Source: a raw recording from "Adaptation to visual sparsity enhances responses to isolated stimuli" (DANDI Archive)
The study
The authors use two-photon imaging of genetically targeted motion-vision neurons in the optic lobe of living, head-fixed Drosophila viewing light and dark patterns. They ask whether and how ON-pathway (brightening) and OFF-pathway (darkening) neurons adapt to stimulus sparsity, that is, whether contrast changes are rare and isolated or dense.

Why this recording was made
It is one of many across cell types and flies, not chosen for what it shows. Tm3 neurons, ON-pathway medulla cells, express GCaMP6f (brighter = more calcium) in a female aged 2-7 days (+;UASGC6f_+;Tm3_+). One optic-lobe plane is shown. Top: fluorescence. Bottom: difference from each pixel's clip median (grey none, white brighter, black dimmer). This is the first minute (0 to 59.69 s) of 15 min: 195 frames, each averaging 4 raw frames, about 0.31 s apart at the stated 13 frames/s (the file also carries a conflicting rate of 3). Background was subtracted per frame, images smoothed, contrast fixed and borders cropped or filled; motion and bleaching were not further corrected. Stimuli, their times and spatial scale are not recorded; the view may be rotated or mirrored. Speckle is photon noise; paired black and white edges may be motion; faint stripes may be stray stimulus light.

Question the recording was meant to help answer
How does calcium in Tm3 neurons vary over time and across the field during visual stimulation, and does it depend on stimulus sparsity?

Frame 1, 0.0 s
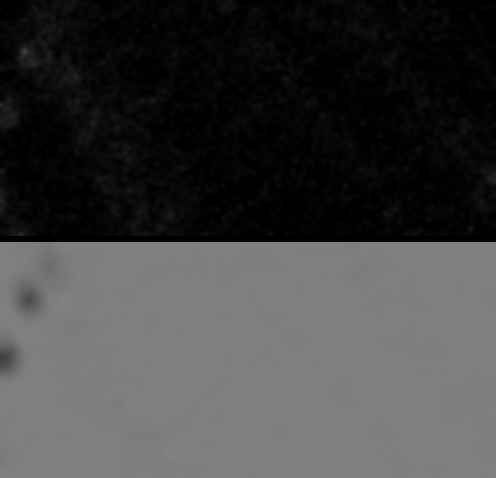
Tm3 neurons are columnar cells of the fly's ON motion pathway, each carrying information about a small patch of the visual world. From other work, photoreceptors drive L1 in the lamina, whose glutamate inhibits medulla cells. Brightening hyperpolarizes L1 and relieves that inhibition, so Tm3 depolarizes, calcium enters, and cholinergic Tm3 synapses excite targets that include the direction-selective T4 cells. Neighbouring Tm3 cells form a retinotopic map, so a local light increment should activate only some of them, while dense contrast changes could recruit many. The experiment asks whether their responses rescale when such events are rare or frequent.

At the start, GCaMP6f reports low calcium across nearly all the Tm3 processes in this plane: only a faint diagonal band, probably part of a neuropil layer, and a few weak patches near one edge rise above the noise. Two compact sites at that edge, and a weaker third beside them, sit clearly below their clip median, so they are usually brighter during this minute. They could be quiet cell bodies or large neurites that later gain calcium, or structures lying slightly out of plane now. The rest of the population sits near its median, with no evident response.

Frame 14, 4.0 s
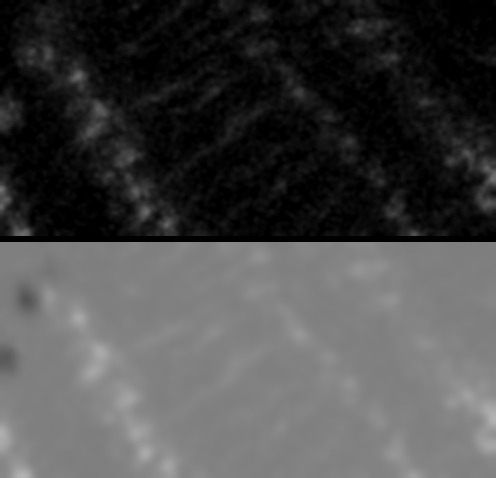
The Tm3 array fires two coordinated calcium transients, a weak one near 1 s that has largely faded by 1.8 s and another rising between 3.7 and 4.0 s. Rapid onset and return to baseline suggest synaptic drive that depolarizes many columns together, probably a broad or dense brightening, although no stimulus times are recorded. GCaMP6f clearance, not only the input, shapes the decay.

Calcium rises in beaded, parallel bands, confirming the earlier faint band as a neuropil layer, and in thin fibres running between two bands. In other work Tm3 dendrites lie in medulla layers M1 and M5 and its medulla output in M9/10 [PMC6845231], so these are probably stacked arbor layers joined by columnar neurites.

The transients differ: the first is strongest along one stretch of an outer band, the second along another stretch and in the opposite band. Different columns may be driven, or the frames may catch different response phases. The compact edge sites are still below their median at 4.0 s, but one has already doubled its signal, so they are probably joining this response rather than standing apart from it.

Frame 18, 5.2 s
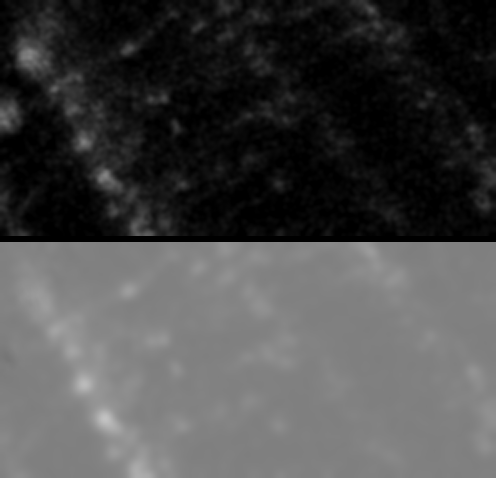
The second Tm3 transient peaks at 4.3 s in all three bands and in the fibres crossing between them. Every layer and stretch reaches half of its peak within about 0.2 s of the others, as expected if a shared ON input depolarizes whole columns together. Calcium then falls over about a second, and unevenly: by 5.2 s the middle and farthest bands keep only some 15 to 20 per cent of their rise, while the distal band and the fibres keep about a third, and a few distal beads stay conspicuous. Those neurites may receive longer input or clear calcium more slowly.

The compact sites join this response strongly. They jump from well below to clearly above their median by 4.3 s, peak one frame later than the neurites, and remain visible at 5.2 s as the bands dim, one of them still above its median. Their rounded form, lag and slow decay suggest cell bodies, where a small membrane-to-volume ratio slows calcium clearance. If so, the neighbouring band is probably a distal medulla layer.

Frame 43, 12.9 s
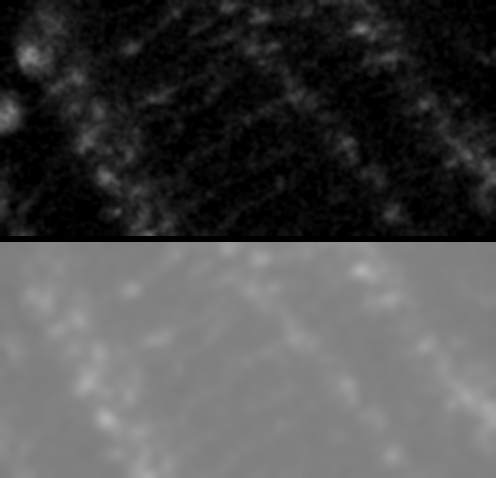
The Tm3 population fires a regular train of field-wide calcium transients, peaking near 6.5, 8.6, 10.5 and 12.6 s, about two seconds apart counting from the one at 4.3 s. All three bands and the crossing fibres take part each time, rising together, and calcium falls almost to rest in between; 12.9 s catches the start of a decline. Such regularity points to repeated broad brightening, and Mi1 neurons in another fly of this study brighten at nearly the same times, so the drive is very probably the stimulus and not a rhythm of this circuit. Whether this counts as a dense or sparse stimulus is not recorded.

The distal band's rise falls by about 40 per cent after the 4.3 s transient, while the middle and farthest bands lose less, about 20 per cent, and later responses vary around these levels. This could be adaptation, or a first flash with a larger step in light.

The same beads return each time, so they are probably fixed arbors of particular columns. The probable cell bodies lose only part of their calcium between responses, because they clear it too slowly for a two-second gap.

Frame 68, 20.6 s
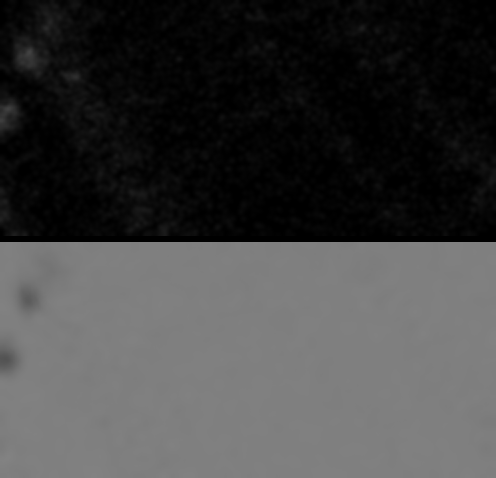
The Tm3 population fires two more strong, field-wide calcium transients, peaking near 14.5 and 16.6 s, and then falls quiet. Both keep the two-second beat and fill all three bands and the crossing fibres; the moderate signal at 15.4 s is the decay of the first. They end a run of seven shared responses that began at 4.3 s. By 18.2 s the neurites are back near their median, and they stay there through 20.6 s.

The distal band's rise is now about half of that at 4.3 s and has been nearly level over the last three responses, so most of the loss came early in the train. Resting signal has not fallen, so bleaching is an unlikely cause.

The probable cell bodies keep losing calcium after the neurites have settled, sinking further below their median from 18.2 to 20.6 s, which supports slow somatic clearance.

The abrupt silence looks like lost ON drive and not gradual adaptation, since the last responses were as strong as the ones just before. Mi1 neurons in another fly also stop after 16.6 s, so a shared stimulus probably ended.

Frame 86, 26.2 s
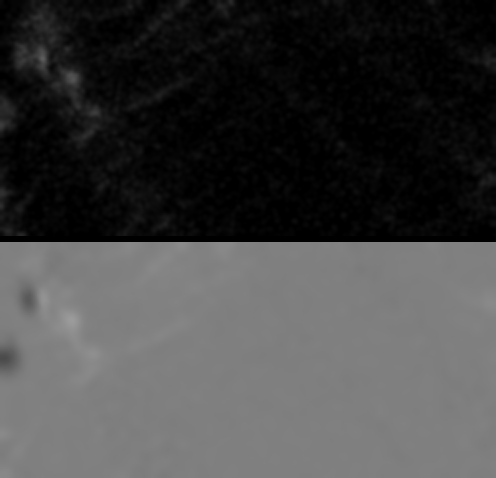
The Tm3 population stays silent for several more seconds, then a restricted group of neurites gains calcium. No neuropil band rises above its median through 25.8 s, so these cells show little spontaneous activity without effective drive. The cell bodies keep sinking slowly, losing a further fifth to a third of their signal between 20.6 and 25.8 s, so their clearance outlasts the end of the train by most of this pause.

By 26.2 s calcium has risen in a short row of beads in the probable distal layer and in a few fibres running inward from it, while the two farther bands remain quiet. This is probably local ON input to a few neighbouring columns, as retinotopy would predict, or the first phase of a broader response. The cell bodies have barely brightened, as expected early in a response that begins in neurites. A narrow lobe touching one of them gains calcium together with the beads and fibres, so it probably belongs to the responding neurites.

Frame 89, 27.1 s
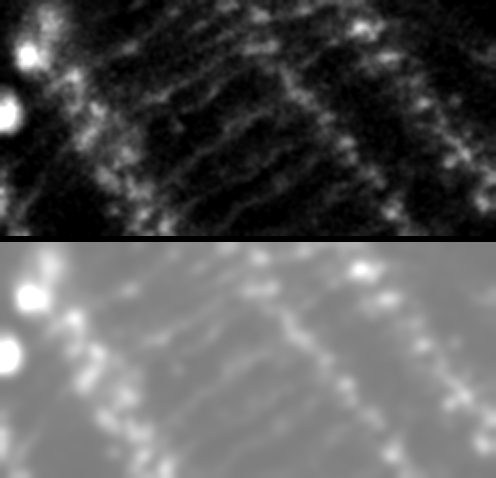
The Tm3 population now fires a broad calcium transient that travels from column to column, so the local onset at 26.2 s was its leading edge rather than a response confined to a few columns. By 26.5 s the first distal beads, their fibres and the adjoining stretch of the middle band are bright. By 26.8 s activity reaches the rest of the distal and middle bands, and by 27.1 s the farthest band is strongly active while the earliest distal beads and fibres are fading. The rise takes about 0.8 s to cross the field, far longer than the nearly simultaneous rise of each earlier shared transient.

The columns run obliquely, so the late farthest band probably belongs mainly to columns reached later, rather than showing slow conduction along each neurite. A bright edge sweeping across the retinotopic map is a likely cause, though stimulus motion is unrecorded.

The probable cell bodies rise from below to well above their median within about 0.6 s and stay bright as the early neurites dim, so somatic calcium can change greatly and quickly; it is clearance that is slow.

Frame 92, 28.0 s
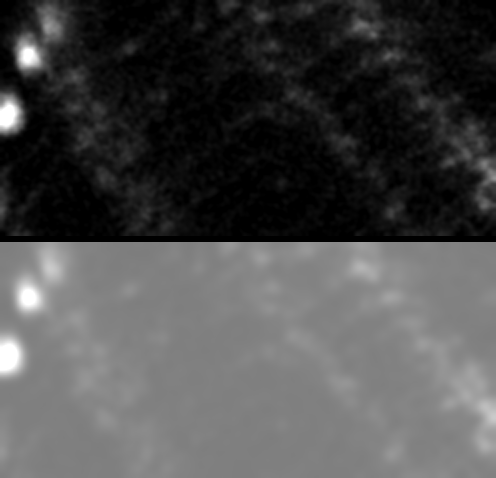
The Tm3 population finishes this travelling response, with calcium clearing first where it rose first. The crossing fibres fade sharply by 27.4 s and are nearly lost by 27.7 s, while the distal and middle bands sink steadily to faint traces. The farthest band holds up longer. Within it, the stretch farthest along the sweep gains calcium until about 27.4 s, stays bright at 27.7 s, and is the strongest neurite signal left now, after other beads in that band have dimmed. This gradient within one layer supports successive activation of columns over slower clearance by the whole layer, although local differences in clearance could contribute.

Loss of most neurite calcium within about a second suggests that the ON drive was brief, as a passing bright edge would produce. The probable cell bodies remain far above their median, further evidence for slow somatic clearance, but their saturated display hides any early decline.

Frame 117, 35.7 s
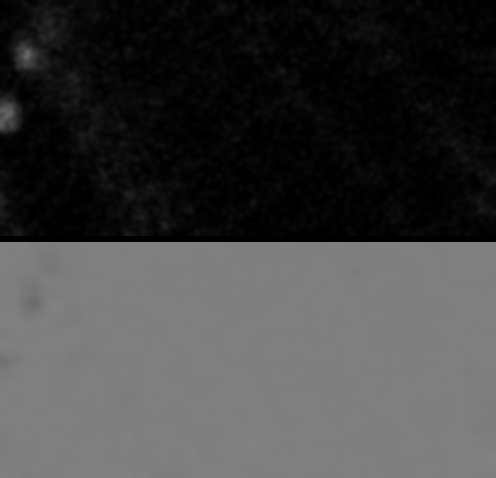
The Tm3 population falls silent after the travelling response, while its probable cell bodies clear calcium over several more seconds. All three bands and the crossing fibres are back near their median by 29.2 s, and they show no response in the moments sampled through 35.7 s. The cell bodies are still strongly bright at 29.2 s, dim steadily from 30.5 s, reach about their median by 34.5 s and sit slightly below it now. GCaMP6f reports much faster decay in the neurites, so slow indicator unbinding alone cannot explain this tail; small membrane-to-volume ratio and calcium buffering in the soma probably do. The smooth decline also argues against another strong response having been missed.

After the 16.6 s response these cell bodies were below their median within about two seconds, so the travelling response loaded them with far more calcium. Stronger or longer drive, or recovered sensitivity after the preceding silence, could explain this, but without stimulus times neither can be favoured.

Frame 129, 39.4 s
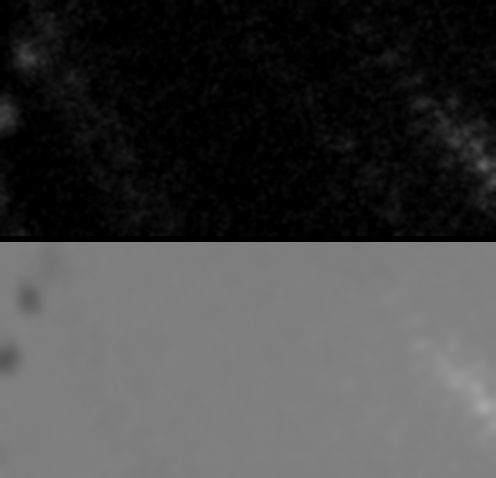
The Tm3 population stays silent for about three more seconds, then calcium rises first in the farthest band. Its neurites remain near their median through 38.8 s. By 39.4 s a row of beads has brightened, most strongly at one end of the visible stretch, while the distal band and crossing fibres stay quiet and the middle band shows at most faint specks.

In the 27 s response this band was the last to fill, so its lead now argues further against slow conduction from the distal layer as the cause of that delay. Probably a local ON input has reached the columns ending here, perhaps an edge travelling the opposite way, but one frame cannot show direction or whether the response will spread.

The probable cell bodies keep losing calcium, sinking clearly below their median by 39.4 s. Their clearance thus lasts about 12 s after the travelling response, and they show no sign yet of the new activity, as at the 26.2 s onset.

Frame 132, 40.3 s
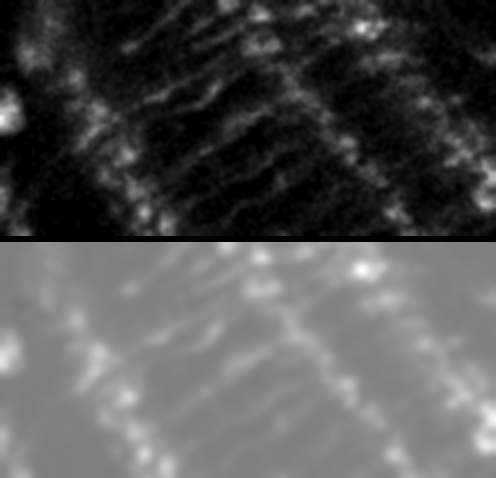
The Tm3 population again fires a travelling calcium response, this time in roughly the reverse order of the 27 s one. The farthest band fills by 39.7 s, when beads of the middle band are also rising. Crossing fibres and one end of the distal band appear by 40.0 s, and the whole visible distal band is active by 40.3 s, as the farthest band dims. Within the distal band and the fibres, activity also moves sideways from column to column, which fits successive recruitment across the retinotopic map. This strengthens the idea of a bright edge moving the opposite way, although the stimulus is unrecorded. The reversal also argues against a fixed delay between layers.

One probable cell body jumps from below to well above its median between 40.0 and 40.3 s, while its neighbour only reaches about its median. Somatic calcium can therefore rise quickly although it clears slowly. The neighbour's body does not itself lie farther along the sweep, so its delay probably reflects a fibre leading to a column that is reached later.

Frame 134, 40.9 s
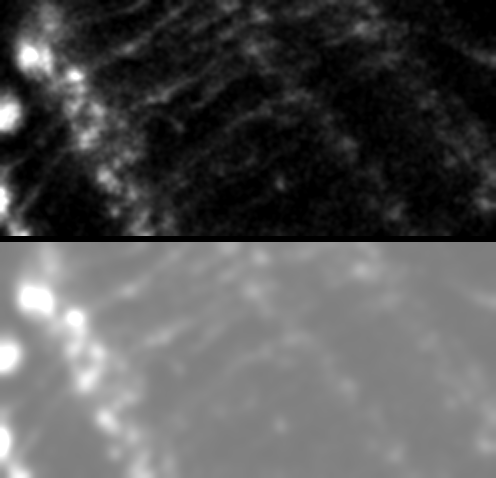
The Tm3 response completes its reverse sweep in the distal layer while calcium clears behind it. By 40.6 s the distal band has brightened overall, most steeply at one end, where beads reach the top of the display range. By 40.9 s that end stays bright while the opposite end fades, so successive columns are probably being driven along the layer. The middle and farthest bands and most crossing fibres are already dim, as expected if the farthest-band terminals now in view belong to columns driven earlier.

The second probable cell body rises far above its median by 40.6 s, confirming that it was only delayed, by about 0.2 s. Thin processes beside the cell bodies become visible; one runs obliquely toward the later-active stretch of the distal band. These are probably cell-body fibres, strengthening the soma identification and showing how a soma's timing can follow its column rather than its own position.

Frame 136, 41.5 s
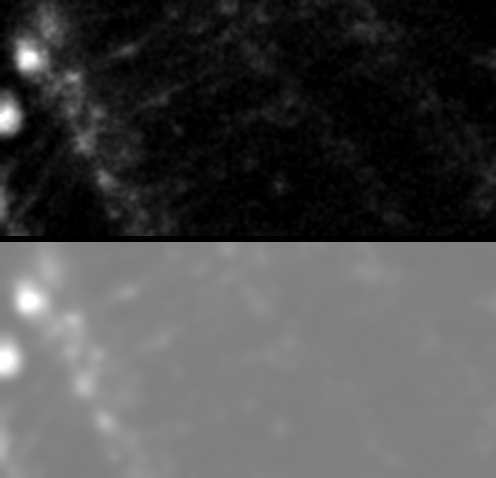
The Tm3 population ends its reverse sweep, and calcium now clears from the distal layer, the last to be driven. Within about 0.6 s its beads drop from near the top of the display to modestly above their median, with no new stretch recruited. The latest-active end also fades, so the ON drive has probably left every column in view. The middle and farthest bands and the crossing fibres keep only faint traces, which fits clearance following the order of activation.

Two rounded cell bodies stay far above their median, again separating slow somatic clearance from fast neurite clearance. The lobe touching one of them fades with the distal beads, so it is probably a neurite or terminal, not soma. A separate bright site farther along the same edge, and the thin processes beside it, also dim quickly. It is probably a neurite too, though a soma only grazed by the plane is possible.

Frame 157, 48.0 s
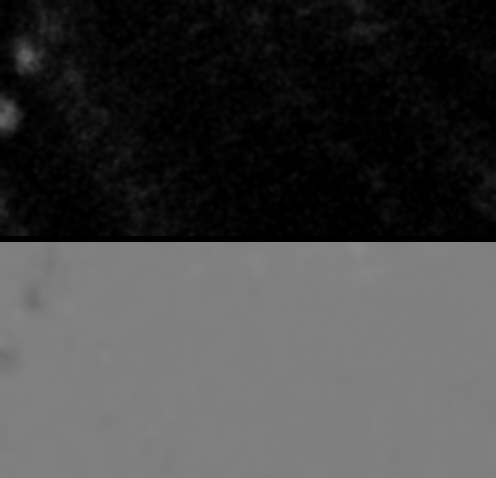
The Tm3 population falls silent again after the reverse sweep, while its somata slowly clear the calcium it left behind. By 42.5 s only traces remain in the distal layer, and from 43.7 s all three bands and the crossing fibres sit near their median. At 48.0 s beads at one end of the middle and farthest bands rise faintly but clearly above their resting level, so a few columns are probably starting a new response.

The two cell bodies dim together and smoothly, reaching about their median near 46.5 s and dipping slightly below it now. This repeats the slow tail seen after the 27 s sweep, so it is probably a stable property of somatic calcium handling, whichever way activity travels. They reach their median in about 5 to 6 s rather than about 7 s, perhaps because they took up less calcium, but saturation hid both peaks.

A fainter patch just beyond one soma also stays raised at 42.5 s and then fades slowly, unlike the lobe touching that soma, which has mostly cleared with the neurites. The patch is therefore probably another soma, partly out of plane.

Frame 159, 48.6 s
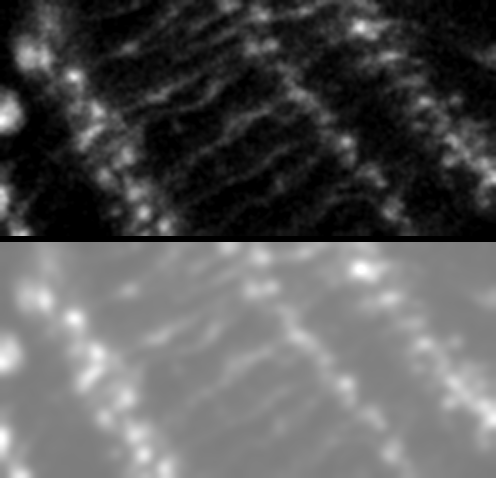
The Tm3 population breaks its silence with a rapid, field-wide calcium transient. By 48.3 s calcium is strongest at one end of the middle and farthest bands and in nearby crossing fibres, continuing the faint start seen there at 48.0 s, while the rest of those bands and the whole visible distal layer are only faintly raised. By 48.6 s all three bands and the fibres are strongly active.

Recruitment is uneven, the leading end rising about 0.2 s before the rest, but almost the whole field passes half of its rise within about 0.35 s, against 0.8 to 0.9 s in the two sweeps. Both somata rise well above their median in the same frame interval rather than one after the other. An edge crossing the map in a direction that reaches most of these columns almost at once, a faster edge, or a broad brightening with unequal delays could explain this. The vigorous response after several quiet seconds shows that the silence was not lasting loss of responsiveness, though it cannot reveal whether sparsity changed its gain.

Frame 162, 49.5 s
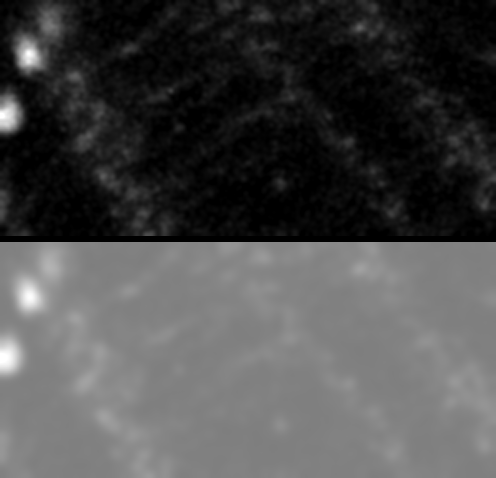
The Tm3 population ends this transient with calcium clearing almost together throughout the field. All three bands and the crossing fibres are still strongly active at 48.9 s, weaken sharply by 49.2 s and keep only traces now. No bright front passes along or between the layers, unlike the two sweeps. This favours brief ON drive shared by most columns, though a fast edge could still explain the uneven start, and averaging in about 0.3 s frames could blur it.

One soma keeps gaining calcium to 48.9 s while the neurites are already dimming, and both somata stay far above their median now. Somatic calcium thus lags as well as outlasts neurite calcium, probably because the soma fills and clears slowly.

The lobe touching that soma dims with the distal beads, again as a neurite would. The fainter patch just beyond it persists, as a soma partly out of plane would.

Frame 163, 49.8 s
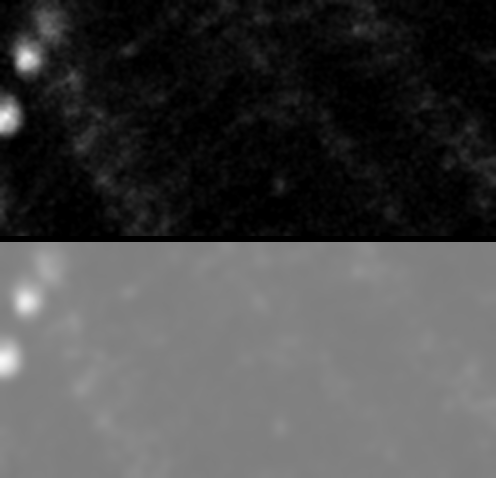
The Tm3 population goes on clearing calcium from its neurites, with no sign of renewed drive. The crossing fibres, weak but traceable at 49.5 s, are almost gone now, and the distal, middle and farthest bands sink together toward their median, leaving only a few faint beads. No layer or stretch of columns gains calcium as the others lose it. This extends the near-simultaneous decay of the last note and again fits brief, shared ON drive better than a slow sweep.

Both somata stay far above their median but look slightly dimmer, so they have probably passed their peak and begun their slow clearance; a small tissue shift in this frame could contribute. The fainter patch beyond one soma holds its signal while the neurites fade, which strengthens the idea that it is a soma partly out of plane. Nothing here bears on whether sparsity changes Tm3 gain.

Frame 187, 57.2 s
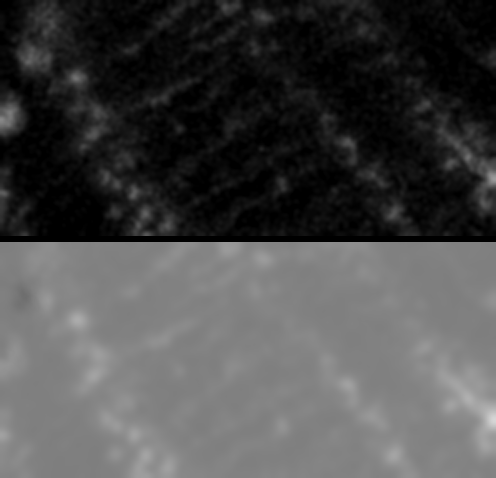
The Tm3 population rests for about five seconds, then starts another travelling response. All three bands and the crossing fibres are near their median by 51.1 s and stay quiet through 56.3 s. The somata meanwhile clear calcium smoothly, reaching about their median near 53.5 s and dipping below it afterwards. The faint patch beyond one soma fades with them rather than with the neurites, further support for a soma partly out of plane. The somatic tail is somewhat shorter than after the 27 s sweep, perhaps because briefer drive loaded less calcium.

Activity begins by 56.6 s at one end of the middle and farthest bands and in the fibres on that side, and peaks there at 56.9 s, when the nearest end of the distal band joins. By 57.2 s that leading end is already losing calcium while the rest of the distal band and the fibres on the opposite side are rising, so columns are recruited in sequence, probably by a moving edge. One soma has nearly doubled from its level at 56.6 s and the other has risen less, so both are only beginning to respond.

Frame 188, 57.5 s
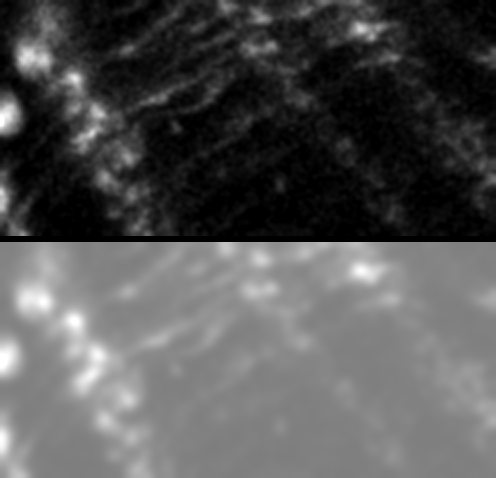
The Tm3 response completes its passage from one set of columns to another. In the farthest band, the end that led loses calcium while a cluster near the opposite end becomes the brightest in that layer. The middle band shows the same handover, its early beads fading as beads farther along brighten. Crossing fibres on the newly active side strengthen while those on the early side fade.

The distal layer gains calcium along most of its length, most strongly in the late-recruited stretch. This opposing change within single layers favours an edge crossing the retinotopic map over one shared flash. The crossing takes about 0.9 s, much like the earlier sweeps, but it comes in two steps: most neurites rise either near 56.6 s or near 57.3 s, with few in between. The drive may have jumped between two patches of the visual field, or the plane may hold few columns that look between them.

Both somata jump well above their median together, with the later set of columns, supporting the view that they had only begun to respond at 57.2 s.

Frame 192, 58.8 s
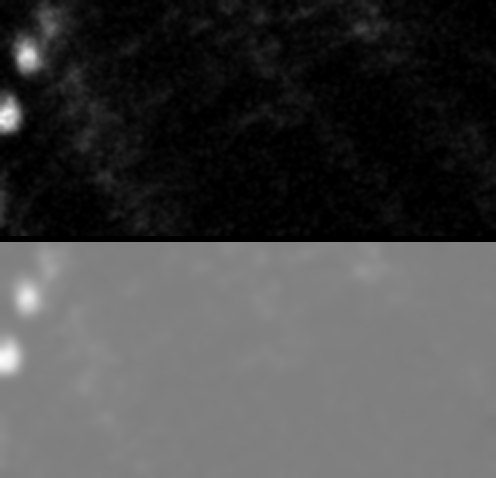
The Tm3 population ends this response quickly: no new stretch of columns is recruited, and calcium clears from the neurites in about a second. At 57.8 s the distal beads and crossing fibres are already weaker, while the late-activated cluster in the farthest band stays bright. That cluster is still the strongest spot in its layer at 58.2 s, after the band's early end has almost faded, as expected if an edge reached its columns last; slower local clearance could add to this. By 58.8 s all three bands are faint traces, so ON drive has probably left every column in view.

Two rounded somata remain far above their median, repeating the slow somatic tail. The lobe touching one soma fades with the distal beads, again favouring a neurite, whereas the patch beyond it persists like a soma. The separate edge site flanked by thin processes loses its signal within about a second, so it is probably a neurite too, though a soma only grazed by the plane is not excluded.

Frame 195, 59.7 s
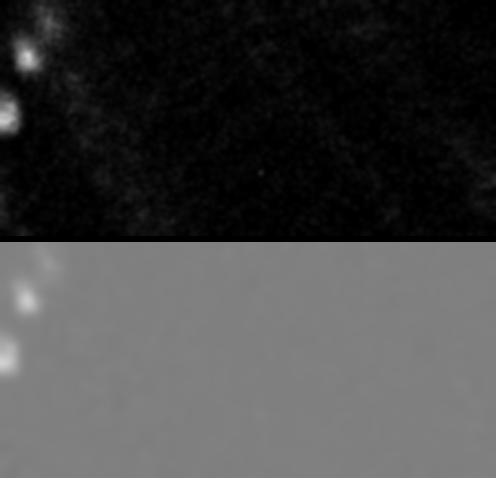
The Tm3 population completes its neurite clearance and shows no new response as the clip ends. The middle and farthest bands and the crossing fibres reach about their median by 59.4 s, and the last faint distal beads follow by 59.7 s. The late-activated cluster in the farthest band also fades away by 59.4 s, so its lingering signal was a short tail, as expected if its columns were driven slightly later, and not sustained input.

Both somata dim together, frame by frame, but remain clearly above their median, and the patch beyond one of them declines just as slowly. This repeats the slow somatic tail and further supports that patch as a soma partly out of plane.

Across this minute, Tm3 calcium comes in brief responses, some shared across the field and some travelling, separated by silence. Strong responses after quiet gaps show preserved responsiveness, but without stimulus times they cannot show whether sparsity changes gain.

